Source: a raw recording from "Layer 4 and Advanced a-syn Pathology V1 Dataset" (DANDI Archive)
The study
Alpha-synuclein preformed fibrils, which seed Lewy-like aggregates, were injected into mouse primary visual cortex (V1). Neuronal calcium was then imaged in vivo, in layer 4 at 3-6 months and in other mice at an advanced stage.

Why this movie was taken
It is one of many recordings, not chosen for its content. It shows live Scnn1a-Cre:GCaMP8s mouse 1271 at 4 months after injection; whether it received fibrils or was a control is not stated. GCaMP8s, targeted mainly to layer 4 excitatory neurons, brightens when they fire and does not label aggregates. The run is labelled DG, read as drifting gratings; stimulus times are not stored. Left: two-photon fluorescence. Right: dF/F of the same field against each pixel's 30th percentile in this clip, black 0% to white +127%; fine speckle is noise, embossed edges are tissue motion. Acquired at 10 Hz, four raw frames averaged per frame (0.4 s apart), 0 to 59.6 s, excerpted from raw frames 775-1374 of 1500. Frames were rigidly aligned, smoothed and shown at fixed contrast. Spatial scale is not recorded; the picture may be rotated or mirrored.

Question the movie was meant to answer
Which cells in this V1 field change in calcium signal during the run, when, and how much do they change together or separately?

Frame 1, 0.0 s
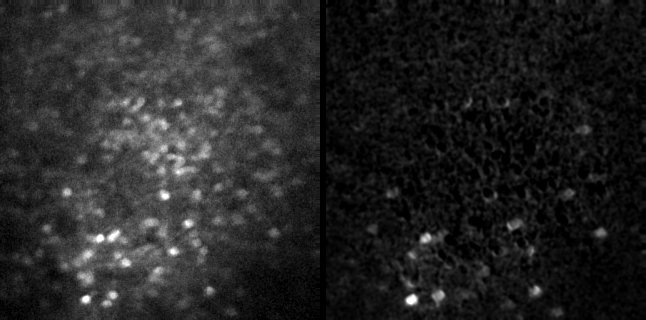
Layer 4 excitatory neurons are the main cortical target of thalamic axons relaying retinal input to V1. When these cells fire, calcium enters through voltage-gated channels and binds GCaMP8s, which brightens quickly; the signal fades as pumps and exchangers clear the calcium, so each cell reports recent spiking. In mouse V1, individual neurons usually prefer certain grating orientations and directions, and neighbours often differ, so drifting gratings should recruit changing subsets, while arousal and locomotion can shift many cells together. The study asks whether alpha-synuclein pathology alters this activity, but this mouse's treatment is unknown and aggregates are unlabelled.

At the start, activity is sparse: roughly a dozen scattered somata stand above their own baseline, several in the same sparser part of the field, with one near the white limit of the dF/F scale. Most of the dense central cluster sits near baseline. Resting brightness is a poor guide to firing, since one strongly fluorescent soma beside that cluster has a dark dF/F core and only a thin rim, probably from slight tissue motion. The active cells may share a stimulus response or be firing spontaneously; one frame cannot show which, nor whether their calcium is rising or decaying.

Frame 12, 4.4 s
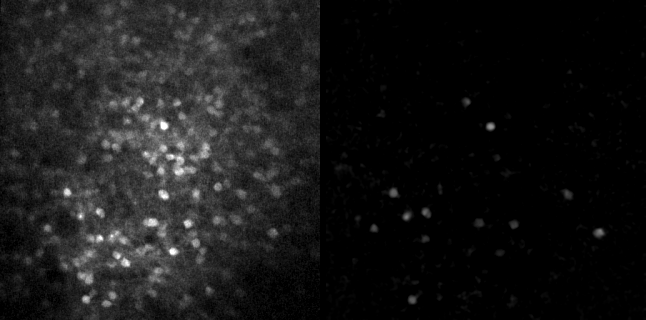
Small groups of layer 4 neurons are taking turns firing, with no single population burst. The neuron that was near the scale limit at the start holds to 0.8 s, then fades over about 2-3 s as firing wanes and calcium is cleared. Others light up by 0.8 s, two touching neighbours peak together near 1.2-1.6 s, and a soma in the previously quiet central cluster jumps to the scale limit by 2.4 s, along with a second strong cell in the sparser region and a weaker distant one.

That cluster soma stays bright through 3.6 s. GCaMP8s normally decays in well under a second or so after brief firing, so it probably kept spiking. One cell that peaked at 0.8 s fades, then brightens modestly again at 4.0 s, suggesting a second bout. Such staggered timing fits different grating preferences, but spontaneous firing remains possible.

By 4.4 s the haze between cells has also dropped across the field, while the somata stay equally sharp. Quieter neuropil is therefore likelier than a focus shift, and since that haze overlaps the cells, part of the somatic dimming may not be reduced firing.

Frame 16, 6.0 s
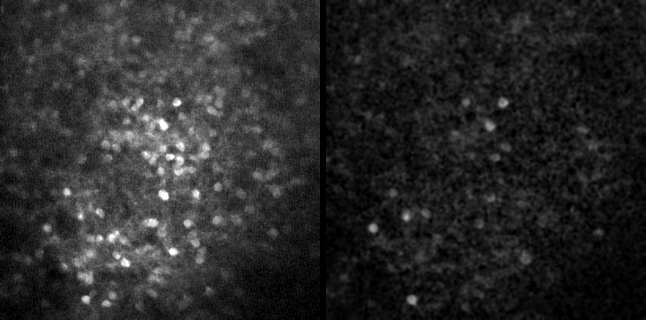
Layer 4 firing passes to different cells while a weak signal rises through the tissue between them. One soma at the edge of the central cluster brightens at 4.8 s, holds to 5.6 s, then fades as a nearby neuron switches on at 6.0 s. Two cells in the sparser region diverge from their neighbours: one dims until 5.6 s and rebounds at 6.0 s, as if firing a second bout, while the other climbs from 5.2 s. The distant cell declines steadily, probably as calcium is cleared after spiking stopped. Because surrounding haze is rising, its fall is not explained by background loss.

That haze reverses the earlier drop, jumping by 5.2 s and growing again at 6.0 s across the field. The somata stay sharp and in register while it rises, so a focus change is unlikely. Summed calcium in dendrites and axons, perhaps from rising arousal or visual drive, fits better; in mouse V1, neuropil signals are known to vary together over at least 200 micrometres (PMC5519560). The somata still change separately on top of it.

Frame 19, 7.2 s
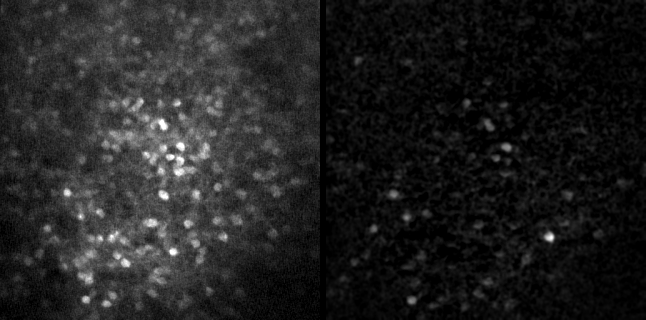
Layer 4 recruits its broadest set so far, then narrows and hands firing to new neurons. At 6.4 s, as the haze peaks, about a dozen somata scattered across the field stand out from their surroundings together, which suggests a shared drive such as arousal or a visual event. Near the upper edge of the central cluster, the soma that was bright at 6.0 s has mostly faded by 6.8 s, consistent with a short burst followed by calcium clearance. Deeper in the cluster, another soma climbs from 6.4 s, peaks at 6.8 s and is already declining at 7.2 s, with an adjacent cell rising and falling more weakly alongside it. A neuron well outside the cluster, near baseline at 6.4 s, switches on at 6.8 s and nears the scale limit at 7.2 s, so it is probably still spiking.

The diffuse haze fades after 6.4 s while cells stay sharp, so its swell fits a brief rise in neuropil activity better than a focus shift. Part of the widespread somatic dimming may share that cause, but the late-rising neuron, brightening as the haze falls, does not.

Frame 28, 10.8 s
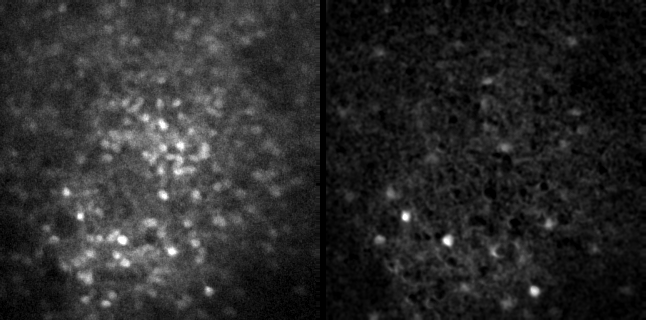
Layer 4 passes through a lull, then a different small set of neurons fires. The neuron outside the cluster that neared the scale limit at 7.2 s declines to near baseline by 8.8 s as its spiking stops and calcium is cleared. Few cells stand out at 8.4 s. By 8.8 s a neuron at the edge of the field, undetectable one frame earlier, has jumped close to the scale limit. It is still bright at 10.8 s, so it probably kept spiking. The cluster soma that fired strongly around 2.4-3.6 s also brightens again, more weakly, at 9.2-10.0 s.

In the sparser region, one weakly active soma builds from 9.6 s, and by 10.4 s it is bright alongside two neighbours. Two stay bright at 10.8 s while the third fades. Their overlap fits a shared grating preference, though chance or arousal remain possible.

Haze rises again after 8.0 s while cells are still sharp, which fits neuropil activity. From 10.4 s the tissue also moves: cells blur slightly, many central somata become dark holes and one shows a crescent. The compact bright somata are not explained by that shift.

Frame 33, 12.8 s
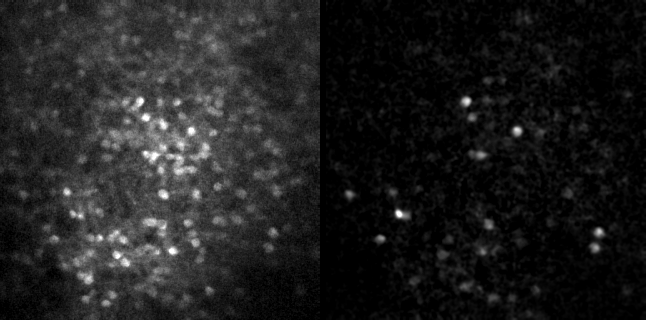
Layer 4 hands firing to a largely new set of neurons as the tissue moves and then settles. Somata smear and take embossed edges at 11.2 s, when the animal may have moved. The haze does not peak with that jolt: it is highest at 12.0 s, after the cells have largely resharpened, and clears by 12.8 s. That order argues against blur as its main source and fits neuropil activity rising with movement and arousal, though behaviour isn't shown.

The two sparse-region cells that overlapped at 10.8 s now part: one is near baseline by 11.6 s while the other stays bright, weakening the case for a shared preference. That survivor dims from 12.0 s as its touching neighbour switches on, reaching the scale limit by 12.4 s. The edge-of-field neuron also fades.

Two close neighbours far outside the cluster brighten in turn, at 11.6 and 12.0 s, and stay up. Three cluster somata stand out by 12.4 s, two growing brighter at 12.8 s despite falling haze. This near-synchronous recruitment probably reflects shared drive, perhaps a new grating, though stimulus times are unknown.

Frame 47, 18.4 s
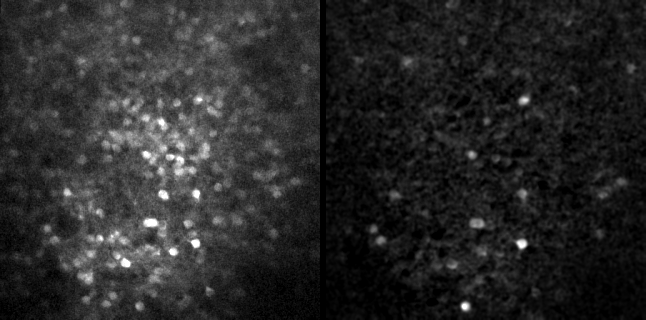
Layer 4 falls into a lull, then a new, scattered group of neurons is recruited. By 13.6 s the cluster somata and the touching sparse-region cells have dimmed together, as expected if shared drive ended, though falling haze contributes. The two distant neighbours also part: one fades while the other stays active to 15.6 s and dims at 16.4 s. That outlasts a single GCaMP8s transient, so it probably kept spiking.

During the lull, one soma below the central cluster is bright at 14.8 s, weak at 15.6 s and bright again at 16.4 s, suggesting separate bouts. By 17.6 s its touching neighbour is bright too. Two widely separated cells, near baseline at 16.4 s, also switch on strongly by 17.6 s and persist, while another climbs to the scale limit at 18.4 s.

This clustered onset fits a new grating or an arousal shift. Haze rises with it from 17.2 s while the cells stay sharp, so neuropil activity is likelier than a tissue shift; neither readily explains such selective, compact increases.

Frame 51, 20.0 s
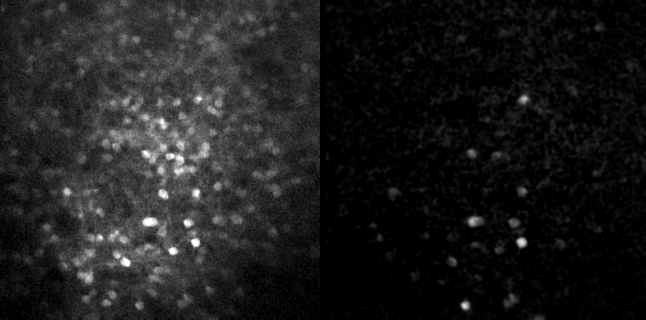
Layer 4 holds a small core of neurons active while weaker participants drop out and a few new cells join. The soma that reached the scale limit at 18.4 s and another near the field edge stay very bright through 20.0 s. Over 1.6 s, that is more than one brief GCaMP8s transient should last, so repeated spiking probably keeps replenishing their calcium.

Two neighbouring cells on the far side of the sparser region decline to near baseline by 20.0 s. Meanwhile a neuron close to the brightest soma, near baseline at 19.2 s, switches on at 19.6 s and is already dimmer at 20.0 s, as expected from a short burst. One member of the touching pair brightens most clearly at 20.0 s.

Haze falls, most sharply at 20.0 s, and probably contributes to the weaker cells' fading. It cannot explain the pair's rise. Sustained and brief responses side by side could reflect different tuning to one grating, or separate spontaneous bouts.

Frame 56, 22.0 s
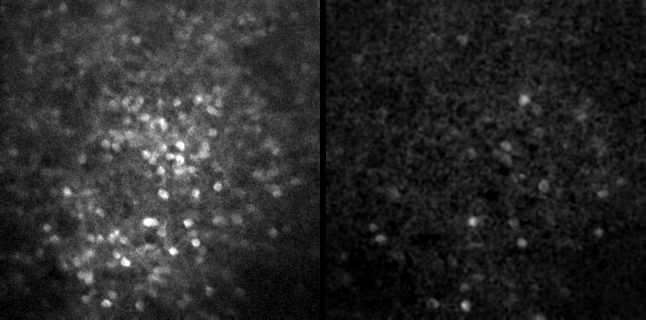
Layer 4 firing narrows to a few persistent neurons, then moves to other cells. In the touching pair, one neuron reaches the scale limit at 20.4 s while its partner fades by 20.8 s. They evidently can fire independently despite their contact. The active member stays near the limit through 21.2 s, probably by repeated spiking, then dims by 22.0 s as firing wanes and calcium is cleared.

A neuron on the far flank switches on abruptly at 20.4 s and decays from 21.2 s. Two neighbours across the sparser region rise together, strongest at 21.6 s, possibly through shared input. The soma at the cluster's upper edge stays active throughout, while the one that peaked at 18.4 s declines.

From 21.2 s haze returns, and by 22.0 s several cluster and flank somata appear weakly. One forms a ring, as expected for cytosolic GCaMP8s excluded from the nucleus. The cells are sharp at this moment, so these are probably weak real responses, partly lifted by calcium in the surrounding neuropil.

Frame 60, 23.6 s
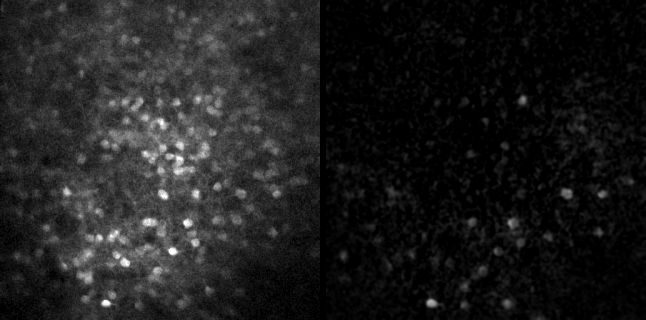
Layer 4 passes firing to a different small set of neurons as the tissue jolts and resettles. A soma at the far end of the sparser region, weak at 22.0 s, brightens at 22.4 s, peaks at 22.8 s a little below the scale limit, and has lost over a third of that rise by 23.6 s. It looks like one burst of about a second followed by calcium clearance, helped slightly by falling haze. The active member of the touching pair fades steadily from 22.8 s, and the two neighbours across the sparser region are near baseline by 23.2 s, declining together as they rose.

Two cells between the cluster and the flank climb from 23.2 to 23.6 s while haze drops sharply, so their calcium rise is not background. The neuron at the cluster's upper edge stays active but weakens.

Embossed edges at 22.4 s indicate a small tissue movement. The ring-like soma and several faint cluster cells fade afterwards, but they had appeared at 22.0 s before this jolt, so motion does not readily account for them.

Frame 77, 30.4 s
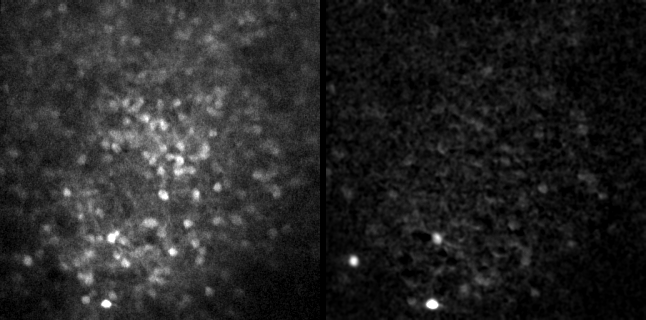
Layer 4 quiets, a modest flank and cluster group responds, and then two neurons in the sparser region become strongly and persistently active with a third joining. By 24.8 s the far-end soma and the two cells between cluster and flank have dimmed along with the haze, consistent with less spiking and calcium clearance. At 25.2-26.0 s two flank-side cells and two stacked cluster neurons brighten together; one of them is the faint ring-like soma of 22.0 s, now clearly active. They persist weakly, and outlast the haze, suggesting real but modest firing.

The far-end soma fires a second, smaller bout at 26.4-27.6 s, then jumps at 28.4 s and stays near the scale limit to 30.4 s. A neuron near the field edge is active from 25.6 s at about half scale and jumps at 29.2 s. The two strong onsets are 0.8 s apart, so a shared grating onset is possible but not exact. A third rises to 29.2 s, dips and returns at 30.4 s. One cell between cluster and flank peaks at 27.6 s and is weak by 29.2 s, a separate short bout.

Blur and dark-edged cells at 30.4 s indicate slight tissue movement, so the cluster's final fading may be partly optical; the compact increases are not.

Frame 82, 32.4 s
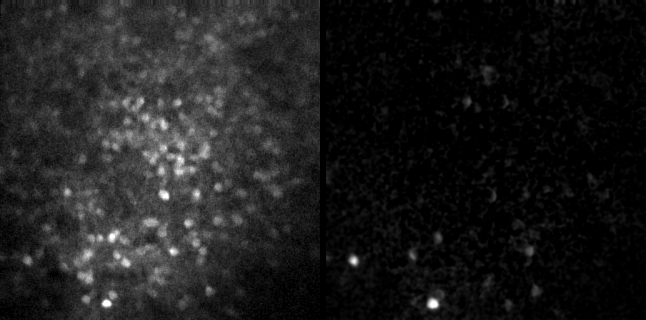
Two layer 4 neurons keep firing strongly while the third of their trio drops out, leaving activity even sparser. The far-end soma stays at or close to the scale limit through 32.4 s and the one near the field edge dims only slightly. Both have now been bright for over 3 s, so repeated spiking, not one slow transient, is the likelier explanation. A sustained grating response would fit, but so would prolonged spontaneous firing.

The third neuron is still bright at 31.6 s, then falls sharply by 32.0 s and is weak at 32.4 s. Its departure weakens the case for a drive shared equally by all three. A nearby soma appears at 31.6 s and persists faintly, perhaps a modest response.

Embossed edges at 31.2-31.6 s show the tissue moving, and cells stay slightly blurred through 32.4 s. Haze drops sharply at 32.0 s, but by far less than the third neuron's signal, so most of that cell's fall is probably reduced firing, and the persistent pair stays bright through it. The central cluster shows only weak flecks, with no clear recruitment.

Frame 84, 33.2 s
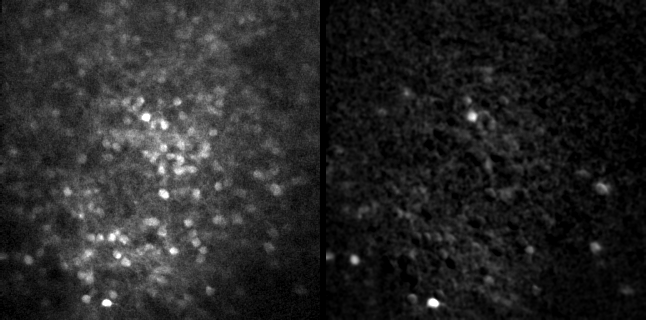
Layer 4 recruits a few new, widely separated neurons while the persistent pair continues. A soma at the upper edge of the central cluster, near baseline at 32.8 s, becomes strongly bright by 33.2 s, and two flank cells brighten in the same 0.4 s step. Such a fast onset fits calcium entry during a burst of spikes, and the near-coincidence could reflect a shared input such as a new grating, though chance or arousal would also fit.

The far-end soma stays near the scale limit, so it is probably still spiking, while its partner near the field edge dims modestly, suggesting less firing.

Haze also rises sharply at 33.2 s. Many somata become dark holes or crescents within it, so a small tissue shift is present, yet cells are sharper than at 32.4 s. Lost focus therefore does not explain the haze, and a neuropil rise alongside the new firing is plausible. The cluster soma's compact jump is unlikely to be optical; the flank cells' rise is less certain because the shift could help reveal them.

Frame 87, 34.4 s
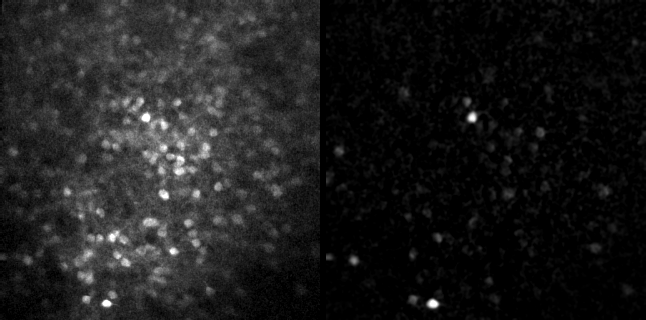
Layer 4 firing narrows to two strongly active neurons as the newer recruits fall away. The soma at the cluster's upper edge climbs to about the scale limit by 33.6 s and holds there to 34.4 s even as haze drops, so its rise was real and it probably keeps spiking. A close neighbour brightens at 33.6-34.0 s but dims by 34.4 s, suggesting a shorter, weaker burst beside a sustained one. The far-end soma also stays at the limit, now more than 5 s after its onset, while its former partner near the field edge keeps fading.

The two flank cells decline to faint signals by 34.4 s. A brief burst followed by calcium clearance fits, but the receding haze and dark holes mean that resettling tissue may contribute. Against that falling background, one cell at the opposite edge of the field appears at 34.0 s and persists, so it probably fired modestly. The scattered faint somata left elsewhere show no coordinated recruitment.

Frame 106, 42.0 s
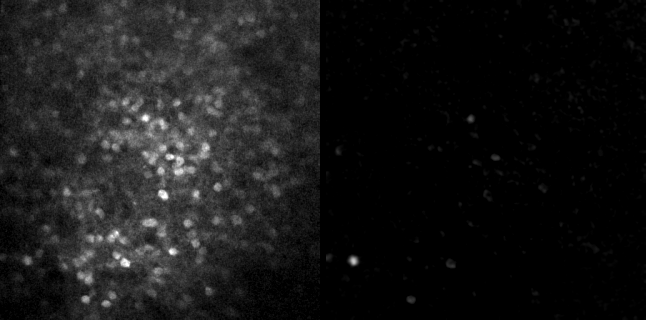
Layer 4 exchanges one persistent neuron for another while the rest of the field stays nearly quiet. The far-end soma, bright since 28.4 s, weakens from 35.6 s and merges with baseline by 39.6 s. Its former partner near the field edge, which never fell to baseline, recovers a little at 35.2 s, sags to 36.8 s, then climbs from 37.2 s to a peak at 38.0-38.4 s and is still bright at 42.0 s. Renewed spiking probably replenished its calcium, so the two share neither the same end nor the same level of drive.

A close neighbour of the far-end soma brightens at 38.4 s, peaks at 38.8 s and fades by 42.0 s, a separate, shorter response. The soma at the cluster's upper edge falls nearly to baseline by 37.6 s, then brightens again from 38.0 s, a second and weaker bout rather than steady low-rate firing.

Haze swells at 38.0-38.4 s, just as these cells rise and with no loss of sharpness, so neuropil activity from a common drive is plausible; it flickers again around the cluster at 40.8 s. The edge neuron stays bright after each clearing. Embossed edges at 35.6 s make the faint flecks there unreliable.

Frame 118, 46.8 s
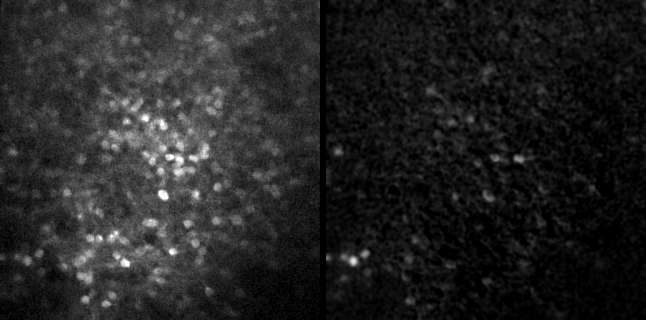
Layer 4 keeps one neuron firing while brief, weak responses pass through the cluster and a small group forms beside the persistent cell. The neuron near the field edge stays active throughout, but its calcium waxes and wanes: it sags to about half of the display range at 43.6 s and peaks at 45.2 s, fitting repeated bouts of spiking. By 45.2-45.6 s close neighbours on either side of it are active too, and they remain so at 46.8 s. Shared local input could explain this, though some signal may come from neurites or overlapping processes.

At the far end of the sparser region, a soma faint at 42.0 s jumps by 42.8 s and then fades over several seconds as firing wanes. One cluster soma peaks at 44.4 s and a flank cell at 45.2 s, each gone or weak by 46.0 s, consistent with short bursts. Two nearby cluster cells stand out together at 46.8 s.

Haze comes and goes. A crescent on the brightest resting soma points to a small movement at 46.8 s, so the cluster pair's recruitment remains tentative.

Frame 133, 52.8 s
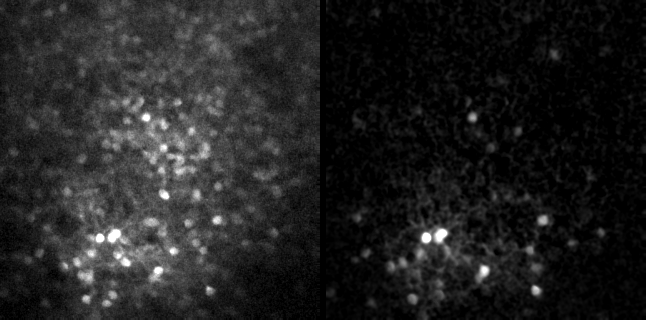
Layer 4 moves its strongest firing from the field edge to a compact group in the sparser region, while other cells join around it. The edge neuron and its neighbours fade from 48.0 s and are nearly gone by 49.6 s, ending a long active bout. A sparser-region soma and the one at the cluster's upper edge rise first, at 48.0 s; the former sits at the scale limit by 49.6-51.2 s. A second sparser-region soma follows at 48.4 s, reaches the limit by 48.8 s and stays there to 52.8 s, probably by repeated spiking. Two touching cells beside it brighten by 49.6 s, weaken by 52.0 s and surge at 52.4-52.8 s, so the group shares an onset but not one time course.

At 49.2 s thin branching processes light up from this group and from the first soma, as expected when calcium enters dendrites during strong firing. Haze around the group at 50.8 and 52.8 s is local too, fitting dendritic and axonal calcium, though out-of-focus light could contribute.

Further cells in the sparser region switch on at 50.8-51.6 s, one reaching the limit briefly, and flank cells join later. The staggered spread suggests shared drive such as a new grating or local excitation. The tentative cluster pair is gone by 48.0 s.

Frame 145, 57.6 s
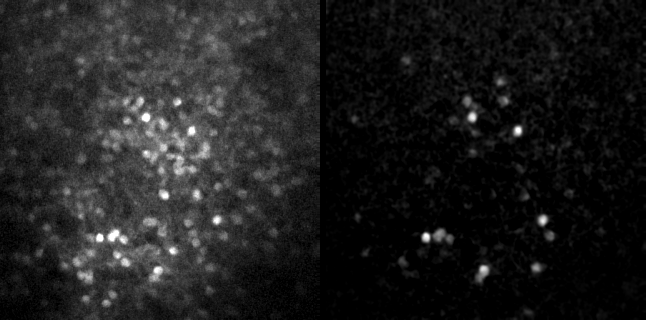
Layer 4 reaches its broadest recruitment of the clip, then activity ebbs in the compact group and shifts toward the central cluster. Around 54.4 s about 16 somata stand out at once, in the group, on the flank, around the cluster's upper edge and elsewhere, while most other cells stay quiet. So many together suggests shared drive. The touching pair stays at the scale limit through 54.8 s, then fades stepwise to about half of that by 57.6 s, as expected if firing wanes and calcium is cleared. The soma beside them dims at 56.0 s but rebounds at 56.8 s, so it probably resumed spiking. A third neighbour joins the pair at 53.6 s and declines with it.

One flank neuron peaks near 54.0-54.4 s and stays active, while the cell next to it appears at 55.2 s, peaks at 55.6 s and fades. A cluster soma that was moderately active at 53.2-54.8 s subsides, then jumps sharply by 57.2-57.6 s, consistent with a fresh burst.

Haze collapses at 55.2 s, yet about 14 somata still stand out from their surroundings through 55.6 s and thin to about 8 by 56.4 s. The decline is therefore probably mostly reduced firing, with slight tissue movement adding embossed edges.

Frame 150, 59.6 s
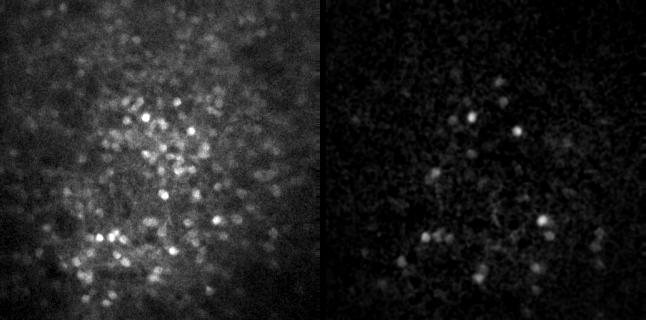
Layer 4 firing ebbs again, leaving two cluster somata and one flank neuron as the strongest cells. The cluster soma that jumped at 57.6 s dims only slightly over 2 s, so repeated spiking probably followed its initial burst. The other, near the cluster's upper edge, is brightest around 58.4 s and then declines. Two cells above it are also strongest then, while a soma deeper in the cluster rises at 58.0 s and fades by 59.2 s. These overlapping responses could reflect shared input, and the brief local haze at 58.0-58.4 s fits neuropil calcium.

In the sparser region, one soma drops sharply by 58.0 s and the neuron beside the touching pair fades from 58.4 s, consistent with waning spiking. Another cell between this region and the cluster brightens by 59.6 s as others fall. Embossing at 59.2 s signals tissue movement, so the faint new flank cells and thin process are uncertain.

Across the clip, small, changing subsets are active, with partial overlap but no whole-population burst; stimulus tuning and pathology effects cannot be determined here.

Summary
Layer 4 excitatory neurons receive thalamic visual input. Spiking admits calcium, GCaMP8s brightens, and the signal fades as calcium is cleared. Here, small changing subsets took turns. About a dozen scattered cells were active at 0 s. Broader sets lit up at 6.4 s and 12.4-12.8 s, the latter including three cluster somata, and others formed at 17.6-18.4 s, with lulls near 8 and 14-17 s.

From about 29 to 47 s, activity was sparser and dominated by a few persistent neurons: the far-end soma from 28.4 s to about 36 s, the upper-cluster soma from 33 s with a gap near 37.6 s, and the field-edge neuron, strongly active with dips from 29 s to about 48 s. Such long signals probably reflect repeated spiking. A compact sparse-region group with visible dendrites took over from 48 s, and recruitment widened to about 16 somata at 54.4 s before shifting to cluster and flank cells by 59.6 s. Haze rose and fell across the whole field by about 10-20% while somata usually stayed sharp, so it was probably mostly neuropil calcium; brief tissue shifts (10.4-11.6 and 31.2-32.4 s) added to it.

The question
The movie answers this partly. Which cells change, and when, is clear for compact somata. Different sets are bright at 0, 12.8, 23.6, 42.0 and 59.6 s, and single cells reach or approach the +127% display limit, so their true peaks may be higher. Most cells change separately. Among about 59 clearly responding somata, the mean pairwise correlation is only about 0.04, small but above that of randomly time-shifted traces. Until 47.6 s the largest number active together (11) is no more than such shuffling gives; at 54.4 s it is 16, above the shuffled range of 9-14. The late episode is thus the clearest shared activity, yet members differ in onset and duration and no whole-population burst occurs. The neuropil-like haze is the most widely shared signal. Slight displacement after about 48 s and motion at 11.2, 31.2 and 59.2 s blur weak responses. Grating tuning and any fibril effect cannot be judged.

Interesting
1. Some neurons stay bright for many seconds, notably the field-edge cell for about 20 s. This could be sustained visual drive, spontaneous firing or altered excitability. A spontaneous run of the same mouse a month later also contains cells active for about 15-17 s, so gratings are not required. I am fairly sure of the duration, but not the cause. Stimulus times and fibril-control comparison would test it.

2. Two cluster somata active at 12.8 s, one of them weakly, are both strong at 59.6 s, and one sparse-region soma bright at 0 s is bright again at 59.6 s. Recurring membership could reflect repeated gratings or local ensembles. Confidence is moderate that these are the same cells, and low that they form an ensemble. Trial-to-trial correlations against shuffled data would test it.

3. The soma just below the cluster has high raw fluorescence throughout, yet its dF/F never exceeds about 30%, mostly as a thin rim with motion or haze. It may express more sensor, have high resting calcium, or fire steadily, which a percentile baseline would hide. The mismatch is clear, its cause unknown. Calcium-independent excitation, nuclear-filling checks and targeted electrophysiology could separate these.

